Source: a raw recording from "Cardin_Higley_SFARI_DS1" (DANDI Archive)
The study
MeCP2 regulates gene expression; its loss causes Rett syndrome and its excess MECP2 duplication syndrome. The collection compares large-scale neocortical activity in awake, head-fixed control, MeCP2 knock-down and MeCP2 overexpression mice.

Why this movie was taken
It is one control recording of many (male mouse 101, CRISPR MeCP2 controls), not chosen for its content. No stimulus is listed. Dorsal neocortex, both hemispheres from above; widefield GCaMP (470 nm excitation), brighter with pooled activity of many cells, blood-flow corrected by the authors. Left: fluorescence, fixed contrast, gamma 0.7. Right: dF/F against each pixel's clip mean, -4.7% (black) to +6.6% (white). Imaged at 10 Hz, 3 raw frames averaged per frame (0.3 s), 200 frames, 0 to 59.7 s, from raw frames 8420-9019 of 27895. Wheel speed (2 s means): running at about 0-2, 10-20 and 54-58 s, near zero otherwise. Face movement was highest in about the same periods (and 20-22 s), with smaller rises between. Limits: spatially subsampled, smoothed and interpolated; no motion or bleaching correction in making the clip; midline and rear-vein changes are likely residual blood signal, mottling is noise. Scale not recorded; the picture may be rotated or mirrored.

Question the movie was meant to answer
How does cortical fluorescence vary over space and time in this awake control mouse, and does it vary with running or face movement?

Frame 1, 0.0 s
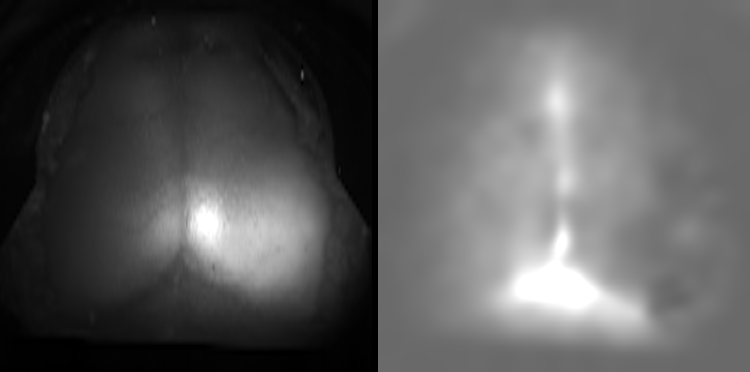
The two cortical hemispheres of an awake mouse lie side by side here, divided by the midline where the superior sagittal sinus drains back to the large transverse veins behind the cortex. When neurons fire, calcium enters them and GCaMP brightens, so each point reports the pooled activity of many cell bodies and processes, slowed by the sensor over tenths of a second. In other work, cholinergic and noradrenergic axons across the dorsal cortex become more active with whisking and walking (PMC10238096), one route by which arousal could shift wide cortical areas together. This control animal shows how that coupling looks with normal MeCP2, the baseline for knock-down and overexpression mice.

The mouse is running now, and medial and central cortex of both hemispheres is already about 2–2.5% above its clip average, while the lateral cortex of one hemisphere is raised by less than 1%. The strongest increase follows the sagittal sinus and the venous confluence, which is beyond the display limit, so it probably reflects venous blood volume or oxygenation that the correction missed rather than neuronal firing. One posterior hemisphere has much brighter raw fluorescence, probably from uneven GCaMP expression or illumination; that steady difference does not mean its neurons are more active.

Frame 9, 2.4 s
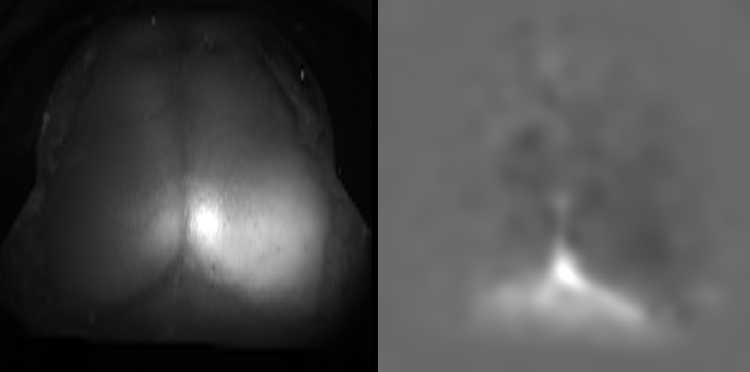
Both hemispheres brighten together and then quiet as the running bout ends. Within 0.3 s the GCaMP signal climbs from a moderate rise to about 3–5% above the clip average over most dorsal cortex, stays high to about 1.2 s, and falls by about half by 1.5 s. By 2.4 s most of the cortex is at or slightly below its average.

So broad a rise, with no clear spread from one area, would fit many regions being driven together by arousal and movement-related input. The fall over about a second would fit firing dropping while calcium is cleared and the sensor unbinds it.

Neuronal activity is not the only possible source, because the sagittal sinus rises and falls with the cortex. The venous confluence brightens too but outlasts it, still about 4% above average at 2.4 s, as a slower blood signal would. In other mice, total haemoglobin drops in the large draining veins at the start of locomotion (PMC11931294), which would let more light through. The rise is larger in the dimmer hemisphere, where any added non-neuronal light would make a bigger fractional change, so that asymmetry need not mean stronger firing.

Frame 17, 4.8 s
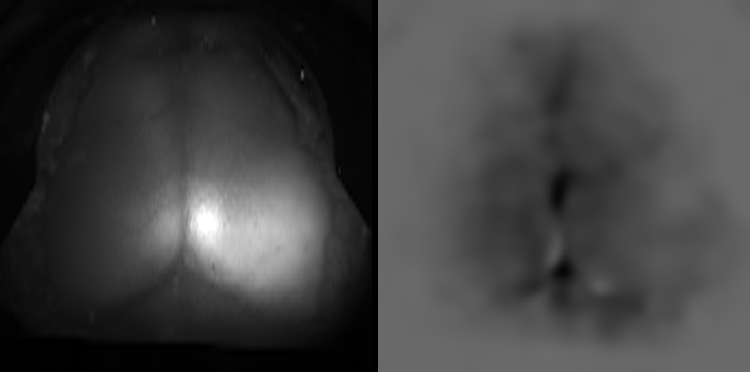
With the mouse now still, both hemispheres sink below their clip average. The cortex stays near average until about 3.3 s, then GCaMP signal drops almost everywhere by 3.9 s and remains 1–2% below at 4.8 s, most strongly in medial areas. A fall this broad and bilateral would fit many regions losing shared excitatory or arousal-related drive after running. Part of it is only the reference: the average includes running, so ordinary rest lies below it. Calcium clearance from the earlier bout probably does not explain this second drop, because the signal had already levelled off.

Blood is the main alternative: in other work, vessels dilate a second or more after activity, and extra haemoglobin absorbs light, so incomplete correction could leave a delayed dip.

The confluence, still bright at 2.7 s when the cortex was already quiet, fades to average by 3.3 s and then darkens with the cortex. Neighbouring dark and bright patches along the sinus probably reflect local changes in venous blood or vessel calibre rather than local firing.

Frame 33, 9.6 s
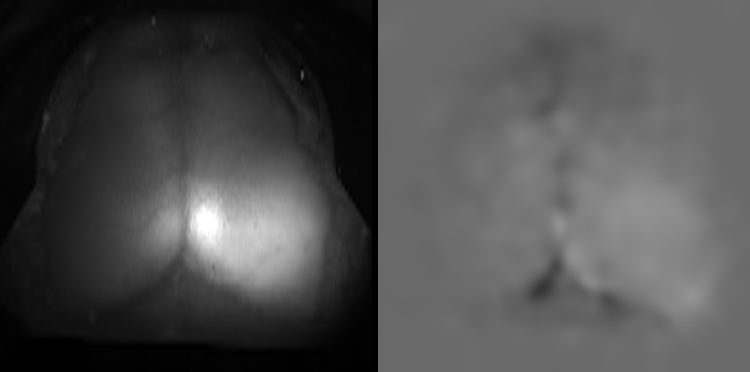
The resting cortex does not stay uniformly quiet: its activity waxes and wanes while the mouse is still. GCaMP signal remains about 1.5% below average through 6.9 s, lifts only part of the way back for about half a second from 7.2 s, and is low again from 8.1 to 9.0 s. The low therefore lasts about five seconds with a brief, partial break, so it looks more like this mouse's resting level than a short after-effect of running. Small shifts in arousal or facial movement could drive the lift.

At 9.3 s posterior and central cortex brightens within 0.3 s to about 1% above average and holds at 9.6 s, while the frontal medial cortex stays slightly low. This is more regional than the first bout's rise. It comes while mean wheel speed is still zero and face movement is not raised, shortly before the next run, so it may reflect arousal or preparation to move. It is strongest in the posterior part of the brighter hemisphere, probably including visual areas, so dim baseline cannot explain this asymmetry.

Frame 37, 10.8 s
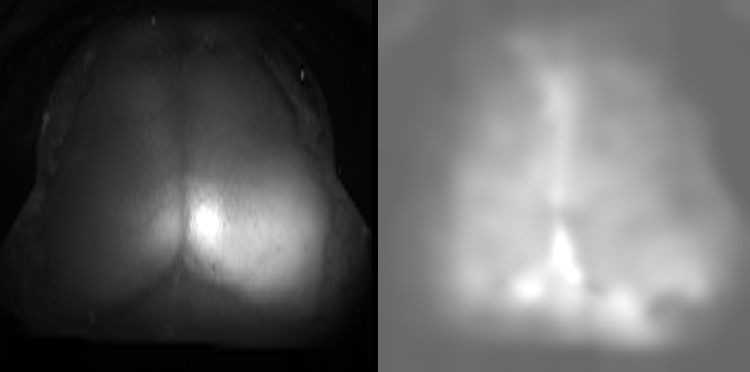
Both hemispheres rise together as the second running bout begins. GCaMP signal is slightly above its clip average at 10.2 s, rises across nearly the whole dorsal cortex by 10.5 s, and climbs to about 2–4% above by 10.8 s. Lateral posterior cortex of the brighter hemisphere reaches its peak first, by 10.8 s, while frontal medial cortex is still climbing. As in the first bout, a jump this fast and bilateral fits arousal and movement-related input driving many areas together, and its return at a second run strengthens the link with behaviour.

The posterior brightening at 9.6 s had largely faded by 9.9 s, so it did not build steadily into this response; my suggestion of preparation to move is weaker.

Part of the rise is probably not neuronal. The sinus and confluence turn from dark to bright between 9.9 and 10.2 s and keep climbing to about 5–6%. The veins brighten mostly in place, so loss of blood from them is likelier than brain movement: in other mice, total haemoglobin falls in large draining veins at locomotion onset (PMC11931294). The increase also extends behind the transverse veins, beyond neocortex, although smoothing could spread it.

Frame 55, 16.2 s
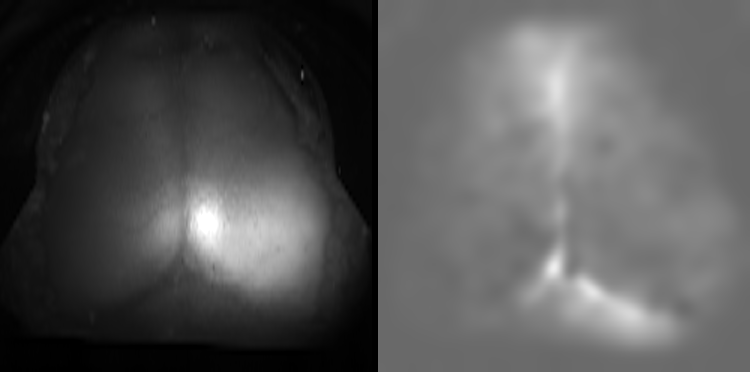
The cortex does not hold one steady level while the mouse runs; its signal comes in surges that differ between regions. GCaMP is raised across most of both hemispheres at 11.7 s. By 12.3–12.6 s lateral cortex of the brighter hemisphere has fallen back to about its clip average, while medial cortex and the dimmer hemisphere only fall by about half, to some 2%. They surge again from 13.2 to 15.9 s, with a brief dip at 13.8 s, and drop to about 1% above average by 16.2 s, with frontal medial cortex still clearly raised. Running lasts to about 20 s, so locomotion alone does not set the level. Shifting arousal, changes in speed or facial movement could pace the surges, but 2 s averages cannot separate these.

The lateral cortex, farthest from the large veins, may show an onset response that adapts. The sustained elevation favours the dimmer hemisphere and areas near the sinus, so it is probably inflated by venous signal. The sharp drop at 16.2 s is hard to credit to firing: the confluence falls from beyond the display limit to about 3% and the area behind the transverse veins dims too, while lateral cortex of the brighter hemisphere hardly changes.

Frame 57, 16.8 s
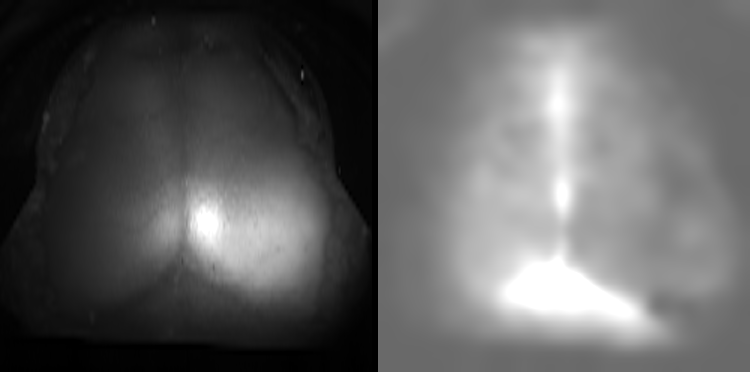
A third surge of the running bout lifts both hemispheres together, which supports the view that cortical signal fluctuates during running rather than following locomotion alone. Most of the cortex is about 1% above its clip average at 16.5 s, with frontal medial cortex about 2%, and the GCaMP signal then rises broadly by 16.8 s, to 2.5–4% in medial cortex and the dimmer hemisphere. A common arousal or movement-related input reaching many areas could recruit them this quickly, perhaps tied to a change in stride or face movement.

The size of the cortical response is uncertain. The venous confluence jumps past the display limit in the same 0.3 s, so its true size is hidden, and the transverse vein of the brighter hemisphere rises by about 3%, as much as the dimmer posterior cortex beside the confluence. The veins brighten mostly in place rather than as shifted edges, which points to a quick change in venous blood more than to brain movement. The much weaker rise in lateral cortex of the brighter hemisphere, under 1%, again fits extra non-neuronal light counting more where baseline is dim and veins are near.

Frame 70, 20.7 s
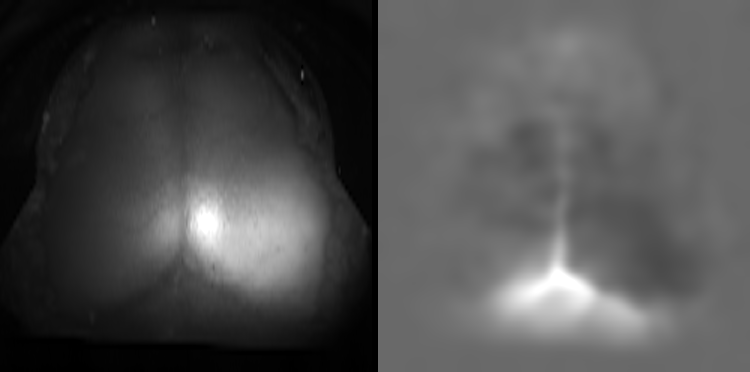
Both hemispheres lose their raised activity as the run ends, repeating the pattern of the first bout. GCaMP signal peaks broadly near 17.1–17.4 s, eases by 18.6 s, firms from 18.9 to 19.5 s, then falls through 20.1 s to about its clip average at 20.7 s. The surge is sustained for nearly 3 s in medial cortex and the dimmer hemisphere, but posterior lateral cortex of the brighter hemisphere is already back near average by 18.0–18.6 s, while the mouse still runs.

A fall this widespread fits withdrawal of shared movement or arousal-related drive. Face movement averages 36 at 20–22 s against 42 just before, but that 2 s mean includes the last raised frames to 20.4 s, so it cannot show whether the face stayed active as the cortex fell. The decline is uneven: posterior lateral cortex of the brighter hemisphere dips below average, as do medial central patches, while frontal cortex stays marginally raised.

The venous confluence is still about 6% above average at 20.7 s, again outlasting the cortical signal, as slow residual blood changes would.

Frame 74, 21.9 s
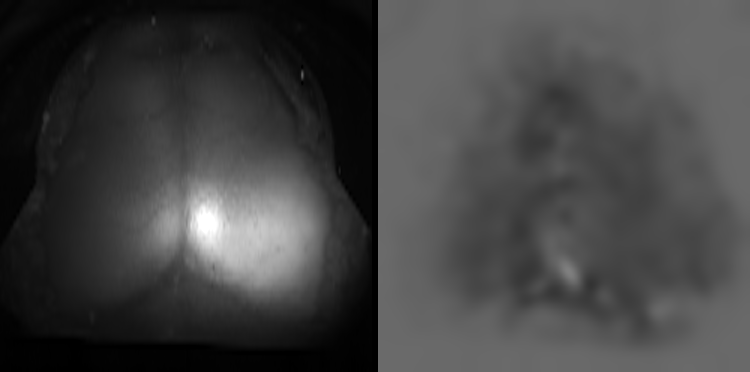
Both hemispheres sink below their clip average after the second run, so activity falls past the near-average level it had reached at 20.7 s. The GCaMP signal drops across central and posterior cortex by 21.0 s, deepens and spreads by 21.3 s, and changes little afterwards. Frontal medial cortex holds near average until 21.6 s and dips only by 21.9 s. Shared arousal-related drive is probably being withdrawn. Frontal areas could be supported longer by facial movement, but the 2 s average cannot show when that ended, and the adjacent sinus, which also stays near average until 21.6 s, could lend them signal.

A low follows both runs, but the first persisted through most of the rest that followed, so this may simply be a return to the resting level. Vessel dilation could still deepen it.

The confluence fades gradually while the cortex is already low, reaching average only between 21.6 and 21.9 s, so the cortical fall does not simply mirror the veins. It outlasts the cortex by about a second, as venous blood recovering slowly after running would.

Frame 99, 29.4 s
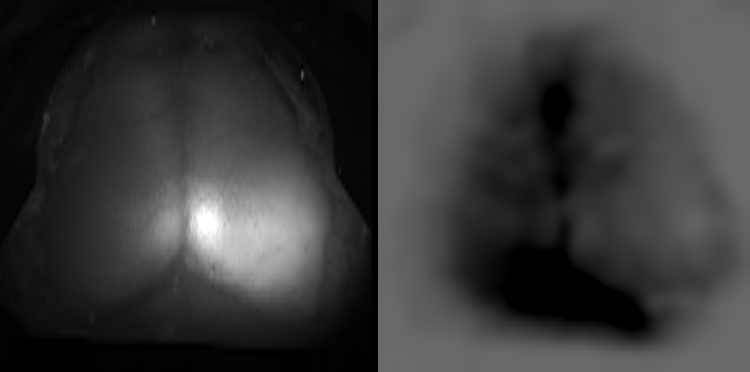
With the mouse still, both hemispheres sink into a deeper low and then part company. GCaMP signal falls from about 2% below average at 23.1 s to about 3% below in medial cortex and the dimmer hemisphere by 24.0 s, and stays there to 28.5 s, with lateral cortex of the brighter hemisphere somewhat higher and fluctuating. At 28.8 s central and lateral posterior cortex of the brighter hemisphere lifts by about 1.5% within 0.3 s, while the dimmer hemisphere eases much less. By 29.4 s part of this is lost: the dimmer hemisphere is 3% or more below, medial cortex of the brighter one about 2.5%, and only its lateral cortex is near 1%. Face movement averages 31 at 28–30 s, up from 14, with the wheel still, so a small facial movement or arousal could have driven the lift.

The later asymmetry is probably largely vascular. The confluence reaches the display limit by 24.3 s, eases slightly at 25.5 s, then darkens over a wider area from 28.8 s, spreading into neighbouring posterior cortex of the dimmer hemisphere. Slow refilling of veins after running, or falling oxygenation, could do this. The dark posterior region is therefore not good evidence of silenced neurons.

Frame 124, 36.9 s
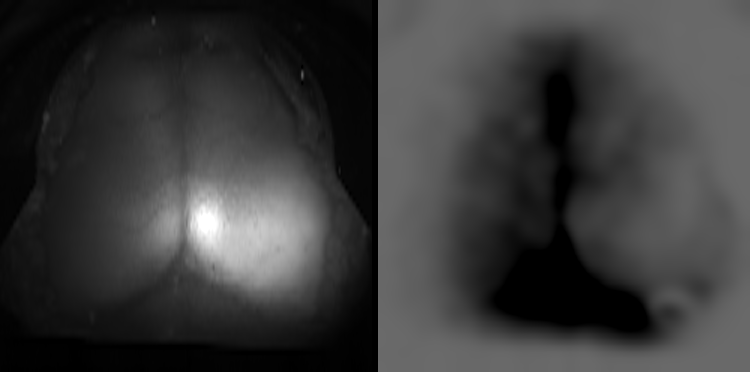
The cortex stays in a low resting state with modest fluctuations and no surge like those during running. GCaMP signal lifts partly and briefly near 30.9, 33.0, 34.8 and 36.3 s. Each time lateral and posterior cortex of the brighter hemisphere comes within about 0.7% of its clip average, while medial cortex and the dimmer hemisphere remain about 1–2.5% below. Between the lifts these areas sink to about 3% below, as at 32.1, 33.9 and 36.9 s, and the lateral cortex to about 1%. The bilateral lifts could be brief rises in arousal or small face movements, but the timing is too coarse to tell. Because the clip average includes the running bouts, a value below it may simply be ordinary rest, so I leaned too heavily on active withdrawal of drive earlier.

The sinus lightens with the lifts and is dark again by 36.9 s, while the confluence stays at or near the lower display limit throughout. This sustained venous change probably reflects residual blood volume or oxygenation, and may contribute to the medial and dimmer-hemisphere lows.

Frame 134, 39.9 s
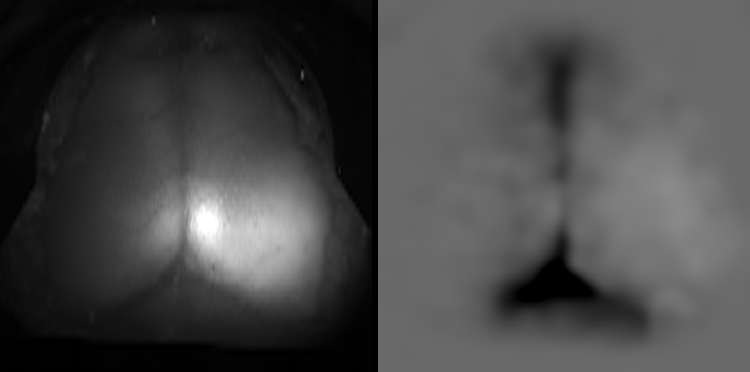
Both hemispheres lift together from their resting low while the mouse is still, so the cortex can brighten broadly without running. GCaMP signal changes little from 36.9 to 39.3 s, with only small patchy shifts and a slow easing of the dimmer hemisphere. By 39.9 s the dimmer hemisphere is close to its clip average, and central and lateral-posterior cortex of the brighter hemisphere is about 1% above it, a rise of nearly 2% on both sides. Frontal medial cortex stays low. A brief rise in arousal or a small face movement, exciting many areas through shared inputs, could do this within 0.6 s, although face movement averages only 20 in this 2 s period. It is weaker than the running surges.

The brighter hemisphere ends higher, but it also started higher, so its neurons need not have responded more strongly.

The dark area of the confluence shrinks slowly until 39.3 s, then recedes sharply with the sinus as the cortex brightens. Residual blood signal therefore probably contributes, especially near the midline, but explains the lateral rise less easily.

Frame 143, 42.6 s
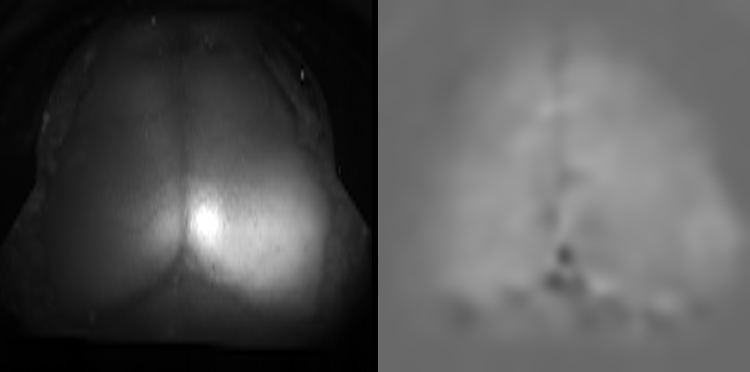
Both hemispheres rise broadly while the mouse is still, the strongest rise yet seen away from running. The lift at 39.9 s had largely faded by 40.2 s, and both sides were 1% or more below their clip average at 40.8 s in most areas. GCaMP signal then returns to about average by 41.4–41.7 s, rises across both hemispheres by 42.0 s, now including frontal medial cortex, and climbs to about 1.5–2.4% by 42.6 s. Recruitment this wide and fast fits shared arousal-related input. Mean wheel speed is zero, so locomotion is evidently not required, while face movement at 42–44 s averages the highest since the second run, so a facial movement may accompany it. The fractional rise is similar in the two hemispheres despite their very different baselines, as expected if it scales with GCaMP rather than being added light.

The confluence is far below average until 41.7 s, recovers about half way by 42.0 s, and reaches average only at 42.6 s. The sinus brightens with the cortex, so residual blood signal may contribute near the midline. Yet cortex, including lateral areas, recovers before the confluence and exceeds it, so vein signal spreading outward explains the rise poorly.

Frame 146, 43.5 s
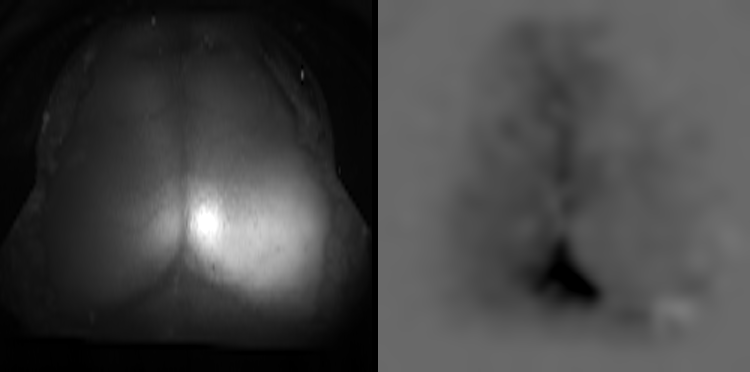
The resting rise proves to be a brief event, above average for about a second and a half. GCaMP signal is already easing in both hemispheres by 42.9 s and is close to its clip average by 43.2 s, with frontal medial cortex already slightly below. A short arousal-related or facial-movement input ending, followed by calcium clearance and sensor unbinding, could produce this decline. The confluence changes much less during this phase, which makes a neuronal contribution more plausible.

The next drop is harder to credit to neurons alone. By 43.5 s cortex on both sides falls to about 1% below average, just as the confluence plunges to about 4% below, reaching the lower display limit in places, within 0.3 s. The vein darkens mostly in place, so returning venous blood is likelier than a brain shift, and it probably deepens the low in medial cortex and the dimmer hemisphere, where the fall is largest. Posterior lateral cortex of the brighter hemisphere, far from the sinus, also falls by about 1%, so part of the drop may be a real decrease in activity.

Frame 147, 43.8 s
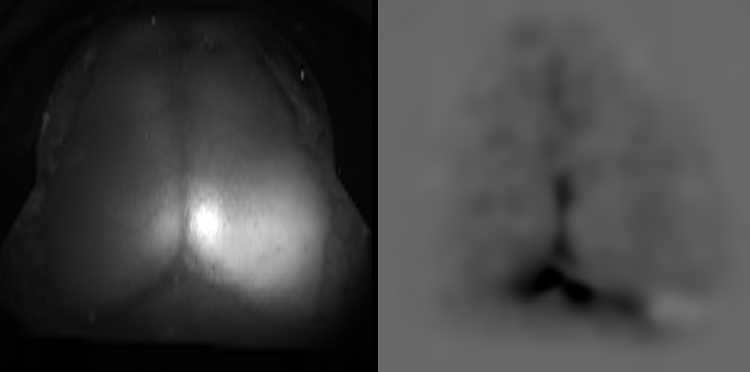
The cortex stays in a shallow, more even low, with no new bout of activity. Medial cortex and much of the dimmer hemisphere recover slightly toward their clip average, while lateral cortex of the brighter hemisphere slips a little further below its own, so the difference between hemispheres seen at 43.5 s shrinks within 0.3 s. These cortical shifts are small, at most about 0.5% and close to frame-to-frame fluctuation, and so are weak evidence of changed firing.

The larger change is along the veins. The dark confluence splits in two and extends along both transverse veins, the posterior sinus darkens, and a bright patch widens beside the vein in the brighter hemisphere. Rearrangement this quick could be local shifts of venous blood or a very small brain movement, and does not report firing. Because medial cortex eases while the adjacent posterior sinus darkens, vein signal spreading outward does not simply set the cortical level.

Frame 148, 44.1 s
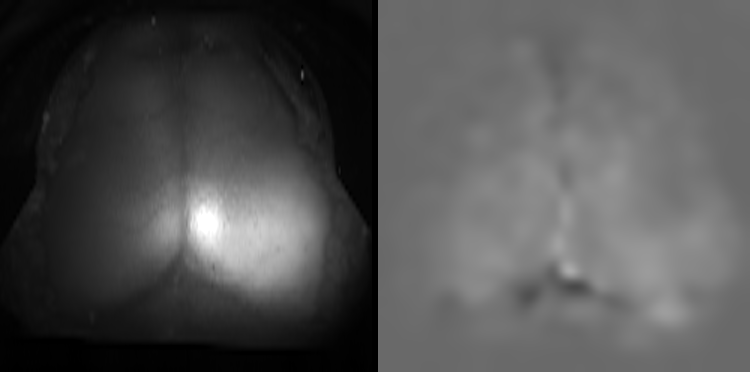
Both hemispheres brighten together again, about 1.5 s after the previous peak. Within 0.3 s the GCaMP signal goes from about 1% below to 1% or more above the clip average across most of the cortex, most clearly in posterior cortex on both sides. Frontal cortex and a mid-lateral area of the brighter hemisphere stay closer to average. Two rises this close together could be repeated brief arousal or movement inputs reaching many areas at once. The wheel, still until now, turns slightly in this 2 s period (mean 2 cm/s), and face movement stays moderately raised, so this rise may accompany a small body movement rather than complete rest, though the averages cannot fix the order.

The veins change more than the cortex: the posterior sinus flips from dark to slightly bright, and the confluence shrinks to faint dark patches beside a bright one. Residual blood signal probably adds to the rise. Posterior lateral cortex, away from the sinus, brightens by about 2.5%, so a neuronal contribution remains plausible, but one frame cannot show whether it lasts.

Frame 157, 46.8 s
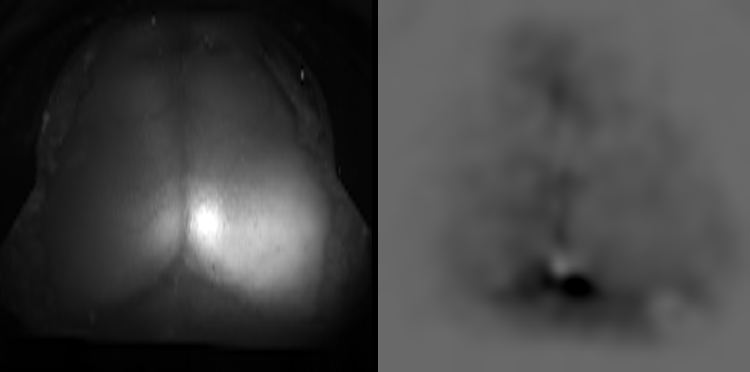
Both hemispheres complete a second brief activity event, so the small rise at 44.1 s was its onset rather than a one-frame fluctuation. GCaMP signal climbs strongly by 44.4 s, most in the posterior lateral cortex of the brighter hemisphere, and is more even by 45.0 s, at about 1.5–3%. All regions rise together from 44.1 s; frontal medial cortex simply rises less and peaks up to half a second later, too small a lag at this frame interval to show an order of recruitment. By 45.6 s both sides are back near or below average, a quick fall that fits firing stopping and calcium clearing. Mean wheel speed is 2 cm/s at 44–46 s, so a small body movement may have accompanied the event.

At 44.4 s the confluence is only near average while cortex is high, which supports a neuronal contribution; at 45.0 s brightening along the sinus and behind the transverse veins shows that some signal is not cortical. The cortex is already low at 45.9–46.2 s, including lateral areas, before the confluence darkens sharply at 46.8 s, reaching the display limit in places. That later darkening probably reflects residual blood signal, and may deepen the medial low.

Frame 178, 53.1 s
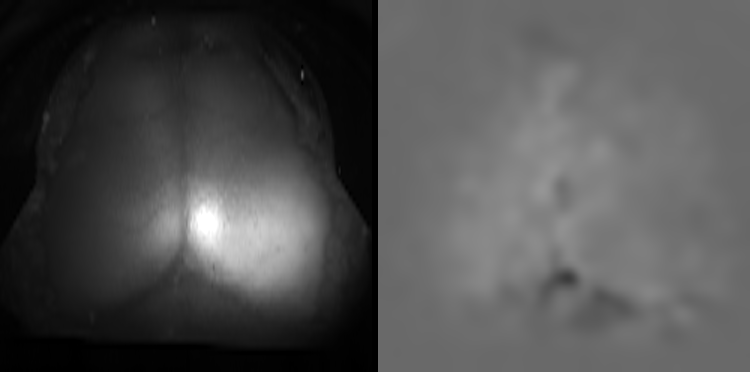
Both hemispheres show a brief rise at 51.3 s and another by 53.1 s, after several seconds of low resting fluctuation. GCaMP signal recovers slightly at 48.0–48.3 s and dips again by 48.9 s. It returns to about average at 51.0 s, with small paired central patches slightly raised, peaks at 51.3 s at about 1% above average in central cortex of the brighter hemisphere, and is below average again by 51.6–51.9 s. Face movement averages 29 at 50–52 s, up from 19, so a small face movement may have driven this event. A second rise spans most dorsal cortex by 53.1 s, about 1.3% in medial cortex and the dimmer hemisphere, while the most anterior medial cortex stays near or slightly below average.

Mean wheel speed is zero until 54 s, so this rise comes before listed locomotion and could reflect arousal or preparation. In other mice, cholinergic and noradrenergic axons also become active before walking begins (PMC10238096). But similar events at 42–45 s led to no sustained run.

The confluence stays dark through 52.8 s and mostly recovers by 53.1 s, so residual blood signal probably contributes. It remains below average while surrounding cortex is above, making a neuronal contribution plausible.

